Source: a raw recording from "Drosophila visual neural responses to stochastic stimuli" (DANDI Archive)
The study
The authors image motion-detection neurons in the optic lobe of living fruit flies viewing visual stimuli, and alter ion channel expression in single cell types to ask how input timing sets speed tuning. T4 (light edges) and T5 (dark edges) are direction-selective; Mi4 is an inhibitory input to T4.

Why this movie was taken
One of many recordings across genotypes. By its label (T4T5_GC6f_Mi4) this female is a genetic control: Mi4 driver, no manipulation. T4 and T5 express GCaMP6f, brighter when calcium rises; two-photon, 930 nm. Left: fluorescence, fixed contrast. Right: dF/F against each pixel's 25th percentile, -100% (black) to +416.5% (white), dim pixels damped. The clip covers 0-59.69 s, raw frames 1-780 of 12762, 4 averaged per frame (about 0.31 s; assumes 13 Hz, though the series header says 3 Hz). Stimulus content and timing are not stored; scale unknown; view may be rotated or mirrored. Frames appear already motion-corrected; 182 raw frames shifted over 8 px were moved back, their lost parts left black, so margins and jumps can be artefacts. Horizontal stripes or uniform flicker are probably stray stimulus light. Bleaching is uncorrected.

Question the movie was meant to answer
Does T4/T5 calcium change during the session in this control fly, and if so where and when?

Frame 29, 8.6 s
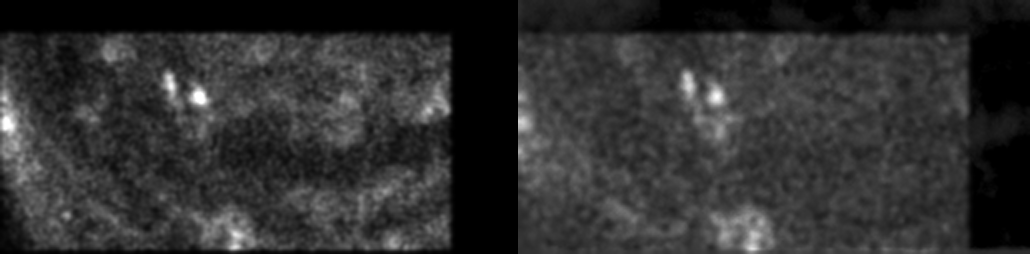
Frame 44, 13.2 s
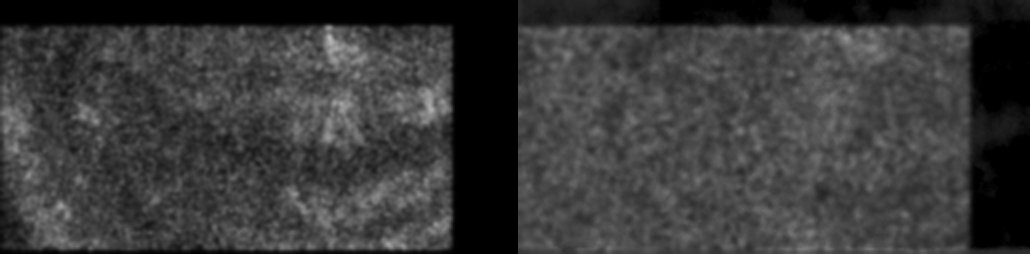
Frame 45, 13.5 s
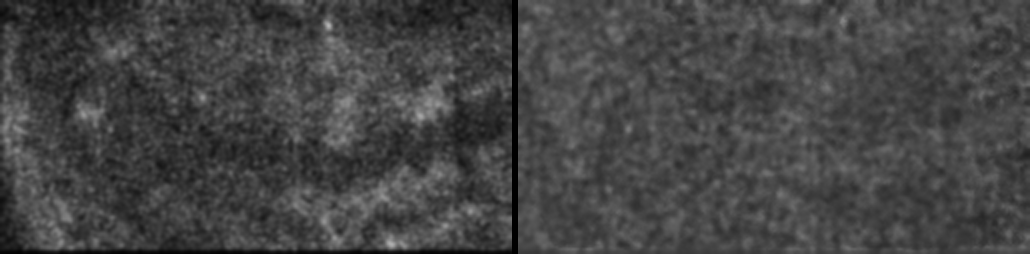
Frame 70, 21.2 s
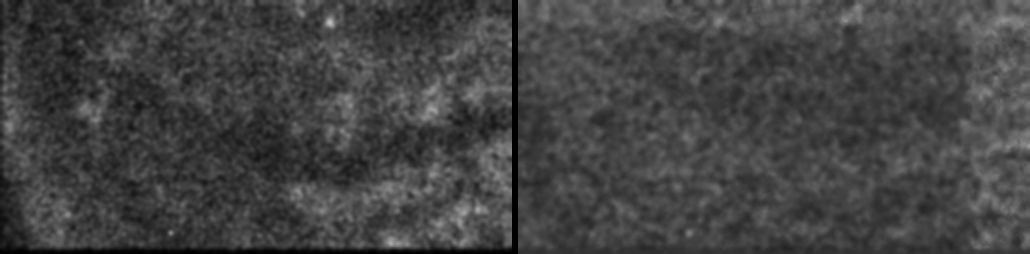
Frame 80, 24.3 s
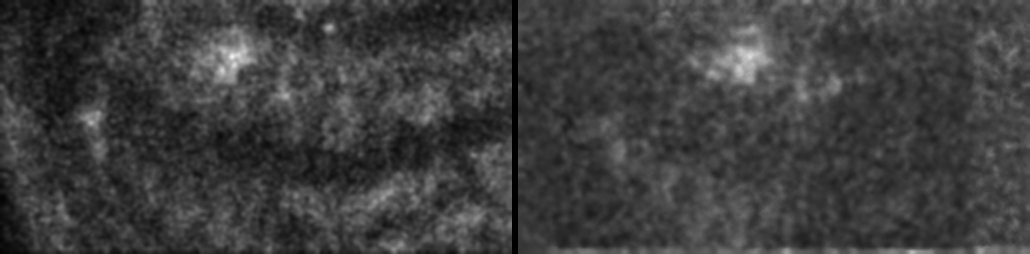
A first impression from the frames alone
Activity at the margin moves the same way in all three brightening bouts, alongside the spots-to-upper-band sequence. The notes treat the marginal strip as one site that rises and falls. Across frames its strongest signal changes position in a consistent direction. At 8.3-8.6 s, 32.3-32.9 s and 57.8-58.5 s the bright focus is high on the margin, near the level of the paired spots. By 10.2 s, 33.8-35.7 s and 59.7 s it lies farther down. In bout 1 a large patch then fires inward of the lower margin at 11.7 s. The inner sites meanwhile pass activity from the spots to the upper band. Retinotopy is established for T4/T5 neuropils. My inference is that one slow edge may be crossing two maps, or two differently oriented parts of one folded map, so this margin may be a second layer or a dendritic neuropil. A tilt or depth change repeated in each bout could imitate the sequence.

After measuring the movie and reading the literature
A margin wave that does not reverse
In one fly's motion-detecting neurons, calcium signal moved the same way along a tissue margin in three of three brightening episodes, although in five of five other flies the order of responses reversed between the first and second episode.

Some tests the claim needs cannot be run here: there is no stimulus log, z-stack or calcium-insensitive channel, and the excerpt holds three light rises out of a long recording.

What is seen: in three of three rises, signal moves down the curved margin of this fly. Its direction survives changes of range; its slope does not, running from about 1.2 to 5 frames per 100 pixels. Landmarks stay within four display pixels and each wave starts before the registration jump of its bout, though much of its travel is in moved-back frames. Frame averaging cannot invent an order lasting up to ten frames.

Background light gives a rough stimulus record. The margin responds in three of three rises and zero of two falls, while other sites in the same fly respond to falls. T4 cells respond to brightening and their dendrites lie in the innermost medulla. I infer that the margin is T4 dendrite, which agrees with the reader's suggestion of a dendritic neuropil.

The reader's single slow edge is weaker. In five of five other flies, sites early in the first rise are late in the second (correlations -0.70 to -0.89), as expected if an edge moves one way and back. In one of them a bright margin shows this directly. In the main fly the early wave does not reverse. A late wave in its two complete bouts does seem to reverse, and two other sites swap order, but its slope in the first bout is flat with another estimator and lost over the full margin. I no longer claim that it is faster.

At the strict threshold, none of five other flies has a site early in both rises, against 149 sites here; at a looser one they have 0 to 22 against 254. One has a weak early bump at its margin in the first rise, which speaks against this fly being wholly exceptional. Scattered light reaching threshold progressively is my best guess, at 45%, and a fixed brightness threshold fits it only loosely. A fixed latency gradient in the ON pathway is possible but weakly supported.

The nearest paper I opened, PMC5582866, covers ON-selective T4 responses; only the wave that does not reverse, in one fly, is left as new. The source paper could not be opened. Later edges in this recording, with the log, would settle it.

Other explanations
(1) One slow edge crossing two maps (first reader), about 15%. For: several ordered sites. Against: reversal in 5 of 5 other flies on the same schedule; a fixed mirror of one edge would reverse too. Raised from 10% because the late reversal in this fly is less secure than I first wrote. (2) A separate stimulus component with constant direction, seen only from this fly's position, about 20%. No log to test it. (3) A fixed latency gradient in the ON pathway, about 10%. Against: no strict case in 5 other flies. (4) Retinal or head movement at light onset, about 7%; PMC10103069 (abstract only) shows retinal movement exists; not measured here. (5) Tilt, focus or misregistration, about 3%. Against: stable landmarks, onset before jumps, rises only. A focus change confined to the strip is not excluded.

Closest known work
Nearest opened: PMC5582866 (passages): T4 respond to ON and T5 to OFF edges, T4 dendrites lie in the most proximal medulla layer, neuropils are retinotopic. Same: ON-only strip, ordered edge response. Differs: direction tuning by lobula plate layer; no same-direction wave in the passages read. What is left as new is only the early wave that does not reverse, in one fly. PMC5047565 (passages): topographic T4/T5 terminal responses to gratings; differs: terminals, no latency waves. PMC6797552 (passages): chiasm anatomy and axis inversion between neuropils; differs: anatomy only. PMC10103069: abstract only, retinal movement. PMC9474608: not readable.

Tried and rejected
WITHDRAWN: my claim that the late wave is faster. It compared different estimators; with one estimator over y 65-190 early is 1.2-1.6 and late -0.1 to -1.1 frames per 100 px, and only y 100-190 separates them in part (1.9-3.4 against 1.3-1.4). CORRECTED: '150 pairs' were peak pairs; the count is 149 unique sites. CORRECTED: other3 is now in the peak-pair test (-0.70; its whole-bout peak measure was -0.27). Late slope by raw peak over the full margin gave -2.04 and +0.23, the opposite signs; the early wave's tail contaminates it, and y 65-190 was chosen after seeing this. Whole-bout peak correlation in the main fly, +0.14, mixes waves. Early cut-offs (33, 110) were set from the main movie. Phase-correlation shift check gave no result, replaced. PROCESSING: averaging 4 raw frames gives 0.31 s steps, so a late wave lasting 2 frames is near the limit; projection is not involved (single plane); the 780-frame excerpt gives 3 rises and 2 falls and cuts the third; moving frames back could shift the strip but landmarks limit this to 4 px; frame 107 was interpolated. Seconds assume 13 Hz.

